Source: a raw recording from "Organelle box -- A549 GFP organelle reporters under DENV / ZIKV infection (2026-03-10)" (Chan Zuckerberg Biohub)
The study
Live A549 human lung adenocarcinoma cells, each well carrying one GFP-tagged organelle marker, were imaged in 3D every 6 h on a spinning-disk confocal in two uninfected wells, one Dengue-virus well and one Zika-virus well. The collection allows marker and cell appearance to be compared over time between conditions. Nobody chose this field for what it shows; it may be uneventful.

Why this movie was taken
It is one of 29 uninfected control fields for this marker (wells A5 and B5; this one is A5). No virus was added. Left panel: GFP-tagged G3BP1, listed as a stress granule marker, as a maximum projection that may not span the whole cell depth; gamma 0.7, fixed contrast, brightest parts may saturate. Right panel: label-free phase of the same field, one plane, reconstructed from brightfield. There is no nuclear, membrane or infection channel. Four frames, at 0, 6, 12 and 18 h after the first; 0.353 µm per pixel, each panel about 211 µm wide. Cells can move, divide or detach unseen between frames. Bleaching, drift and focus are uncorrected. Fields of one well may overlap and are not independent replicates.

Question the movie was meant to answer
Without virus, how is the G3BP1 signal distributed in the cells, and do it, cell shape or cell number change over 18 h?

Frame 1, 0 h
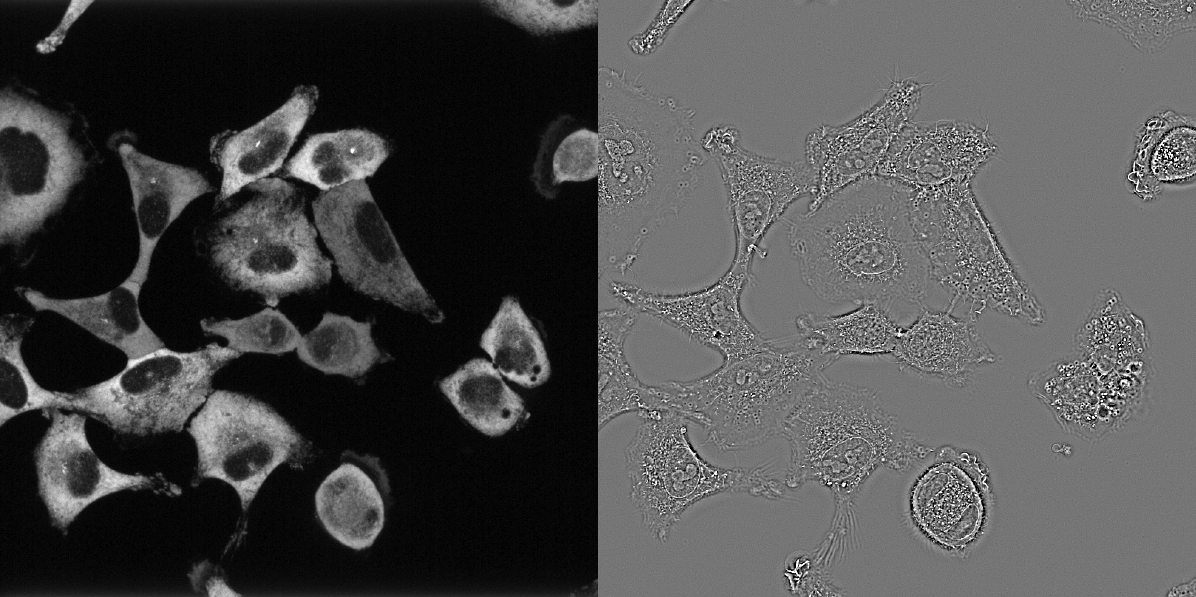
These A549 cells are resting and unstressed by the G3BP1 readout: the protein is spread through the cytoplasm and largely kept out of the nuclei, which stand out as dark ovals. G3BP1 is an RNA-binding protein. In other work, when translation initiation stalls and ribosome-free mRNA accumulates, it binds that RNA and condenses with it into many cytoplasmic stress granules, which dissolve on recovery. Flaviviruses are reported to interfere with this response (PMC6613768), so these uninfected cells set the baseline.

No cell shows that multi-granule pattern. Several carry one or a few small bright spots, often near the nucleus; they could be small G3BP1 condensates or tagged protein gathered at another structure, and one marker cannot decide. Signal level varies between neighbours, probably through uneven expression, while the large central cell's thin lamella, clear in phase, holds too little cytosol to give much signal.

Most of the roughly eighteen cells are spread and polarised, some joined by narrow contacts and one trailing retraction fibres, as expected of motile epithelial cells at low density. Two small cells below the central one have matching low G3BP1 and meet at a phase-bright neck, so they may be recent daughters. Another adjoining pair contains round, G3BP1-free vacuoles or droplets. An oval, phase-dense cell at the lower edge of the group has rounded up, but phase shows two rimmed, nucleus-like bodies at its opposite ends with granular cytoplasm between. It is therefore not entering mitosis; it is probably binucleate, or has separated its nuclei without yet cleaving.

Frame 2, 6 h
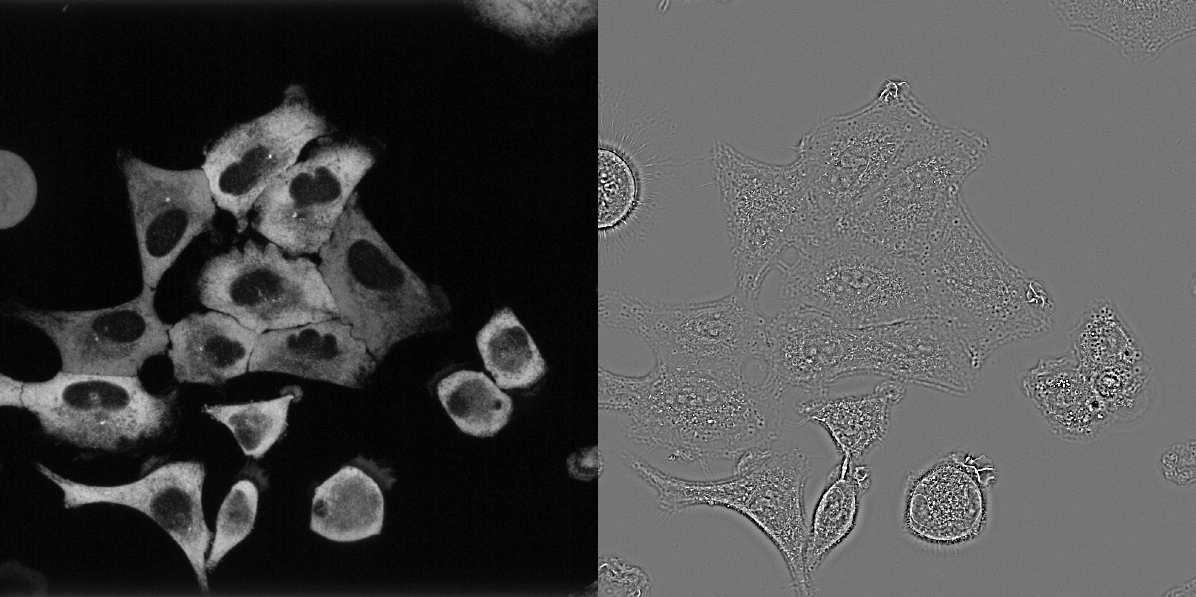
The cells have drawn together into an epithelial island: the central cell has lost its broad lamella and turned polygonal, and the two small cells below it have flattened against it and each other, leaving only thin G3BP1-poor seams. Adhesion through new contacts probably restrains lamellae there, though junction proteins are not labelled.

G3BP1 stays diffuse and cytoplasmic, so the cells remain unstressed by this readout. Several still carry one or two juxtanuclear spots, which fits a small persistent structure better than a stress response, though they could have re-formed between frames.

At the left edge, a round cell about 28 µm across, anchored by radiating retraction fibres, stands where a large flat cell lay. Its G3BP1 is even throughout, as expected once the nuclear envelope breaks down, so it is probably that cell in mitosis. Below the island, a triangular and a spindle-shaped cell share a thin phase bridge and matching G3BP1 levels; they stand near where the cell with trailing retraction fibres was, and are probably its recent daughters. The rounded cell noted earlier has not divided and still shows two nucleus-like bodies at opposite sides, so it is more likely an interphase binucleate cell with weak adhesion than one in mitosis.

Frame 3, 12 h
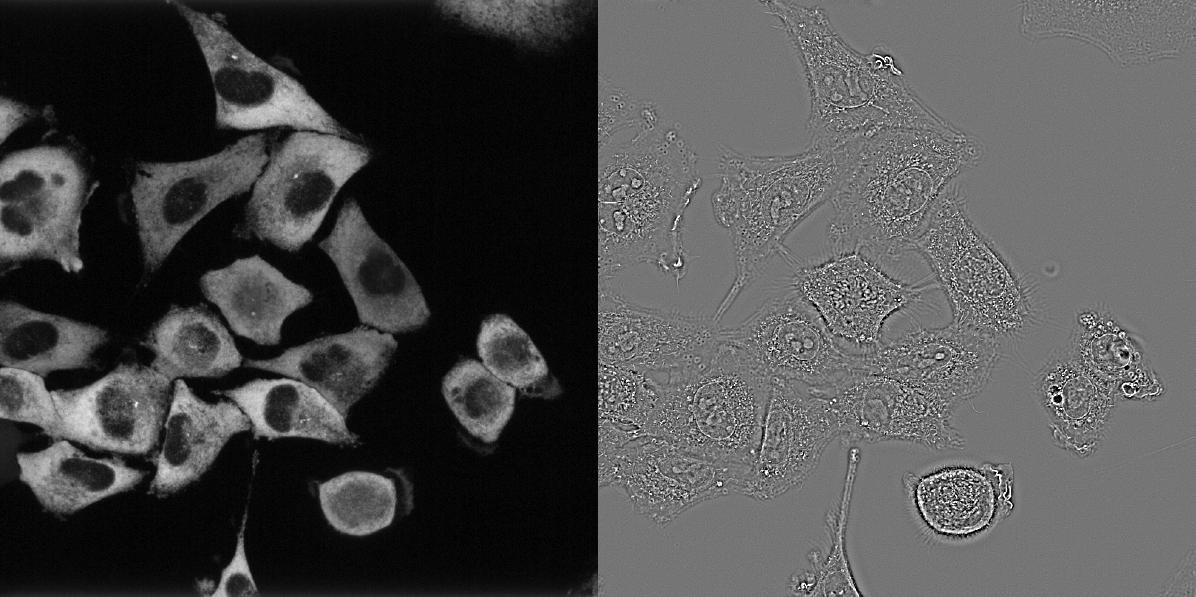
The uninfected cells have rearranged without a stress response: G3BP1 stays diffuse, with only one or a few small spots in some cells. Spots of this kind at a third timepoint weaken a passing stress response as the explanation.

The epithelial island has loosened, so its seams were not durable junctions. The upper cells have elongated, and the apparent central cell has contracted into a thick, phase-dense star held by retraction fibres. It is probably in early mitosis: phase shows short, rod-like bodies in a ring about a clear centre, resembling condensed chromosomes, no nuclear rim is visible, and G3BP1 over the nuclear region reaches about half the cytoplasmic level, against under a tenth in a flat interphase neighbour. Cytoplasm above and below the nucleus could add some of that signal. Below, flattened cells pack into a new cluster, while one cell at the lower edge draws out a long, thin tail.

At the left edge, where the round cell stood, a large, spread cell holds several G3BP1-free, nucleus-like bodies, and a second cell now lies just above it, cut off by the field edge. They may be the two daughters of that mitosis, one with fragmented nuclei, or one may be the undivided cell beside a migrating neighbour. The other rounded cell has still not divided at a third timepoint, so it is unlikely to be in normal mitosis.

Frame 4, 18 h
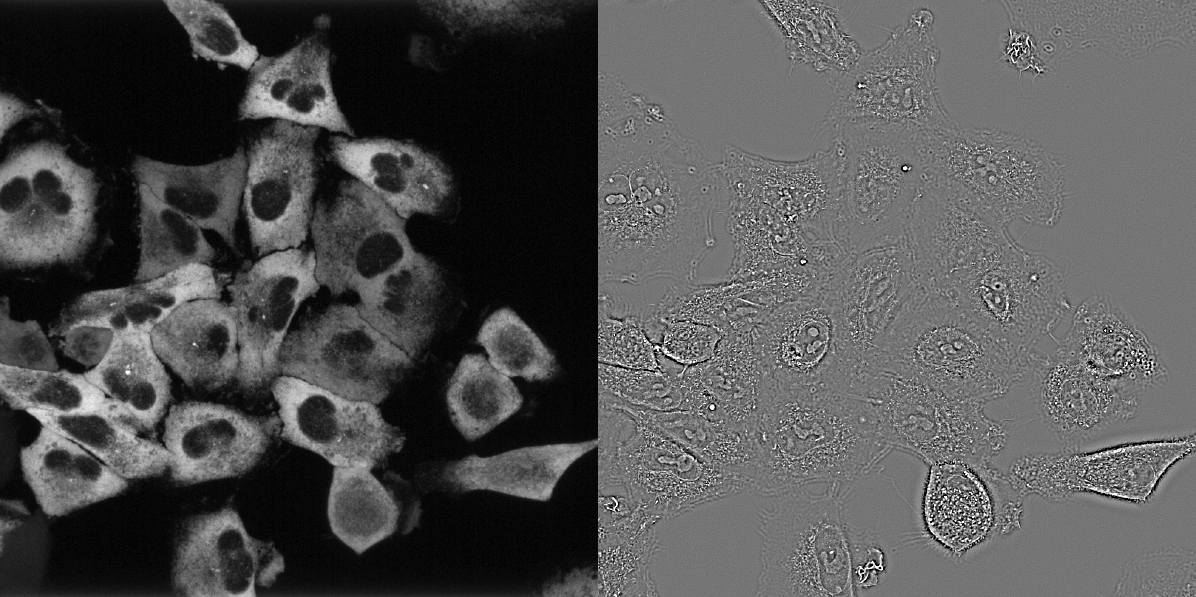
The uninfected population ends denser and still without a stress response. G3BP1 remains diffuse and cytoplasmic; even the cell with the brightest juxtanuclear cluster has only a few spots, so these sparse foci are part of the baseline here.

The loosened cells have flattened into a more continuous island with thin seams. Cells now cover about 45% of the field, against 30% at the start, and their number has risen from about eighteen to the mid-twenties. Division probably contributes: two adjoining cells with matching low G3BP1 stand where one such cell lay, and two small, compact cells of matching low G3BP1, joined at a phase-bright node by the left of the island, look like a more recent pair. Migration into the field may add others. The contracted star is gone; if it was in mitosis it has probably finished, but its progeny cannot be picked out.

Many cells now show lobed or multiple G3BP1-free bodies resembling nuclei. On the right of the island, two such bodies lie with no visible seam between them where a cell with one nucleus was, which suggests failed cytokinesis or overlapping cells. At the left edge, the large cell keeps its cluster, and phase shows apparent nucleoli inside, supporting multinucleation. Faulty mitosis is a plausible cause, unproven without a DNA marker. The long-rounded cell remains undivided but now tapers and touches the island, so it retains some adhesion.

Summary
G3BP1 is a cytoplasmic RNA-binding protein. In other work, it condenses with ribosome-free mRNA into stress granules when translation initiation stalls. In these uninfected A549 cells it stays diffuse and largely outside interphase nuclei at all four times, with only sparse spots, so there is no sign of a widespread stress response.

The cells themselves remodel continuously and keep dividing. At 0 h most are spread, polarised and loosely connected. By 6 h they have drawn into an island with thin seams, a round cell at the left edge with even G3BP1 is probably in mitosis, and two small cells joined by a bridge are probably new daughters. By 12 h the island has loosened and one cell has contracted into a star, probably in early mitosis, with chromosome-like bodies in phase. By 18 h a denser, flatter group has formed, with two more likely daughter pairs. Contacts therefore form and break, as expected of motile, proliferating carcinoma cells.

Lobed or multiple nucleus-like bodies are most widespread at 18 h, but some cells already had them at 0 and 6 h.

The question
The movie answers this partly. Distribution is clear: all four frames show diffuse cytoplasmic G3BP1 with one or a few spots in some cells, and no lasting shift to many granules. A strict count of bright spots gives 8 to 21 in this whole field and 3 to 12 in two other uninfected fields, with no steady rise, but over 100 in one Dengue and one Zika field at 18 h, where many cells carry granules; such a change would have been seen here. Brief granules could have come and gone between frames. Mean signal within cells falls by about 8%, which bleaching or cell spreading could explain. Cell shape clearly changes: spread at 0 h, packed at 6 h, partly contracted or elongated at 12 h, flatter and packed at 18 h. Visible cell number rises from about eighteen to the mid-twenties and covered area from about 30% to 45%. Division contributes, judging by the mitotic cells and daughter pairs, but the share from migration cannot be measured. This is one field, so it cannot represent the control condition alone.

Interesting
1. Lobed or multiple nuclei. The large left-edge cell may have failed cytokinesis after 6 h, but a second cell beside it from 12 h could be its sister, and the cell there at 0 h already had a lobed nucleus with several nucleolus-like bodies, so its abnormality may be older. A cell on the right of the island may have become binucleate between 12 and 18 h. I am fairly confident of abnormal nuclear shape, but not of its cause. A DNA and lamin label with imaging every 5–10 min would tell.

2. Sparse juxtanuclear G3BP1 spots. They recur at every time and could be small condensates, protein gathered near the centrosome, or overexpressed aggregates. I am confident they recur, but unsure that individual spots persist. PABP, DCP1A and pericentrin staining, endogenous G3BP1 staining, and responses to arsenite and cycloheximide would separate these.

3. Cells that do not join in. One apparently persistent rounded cell, with two nucleus-like bodies at 0 and 6 h, never visibly divides and is probably a binucleate cell in interphase; an adjoining pair stays compact while its vacuoles become less evident. Weak adhesion, arrest after failed cytokinesis or slow recovery from damage are possible; confidence is low. Adhesion, viability, DNA and cell-cycle reporters with continuous tracking would test this.

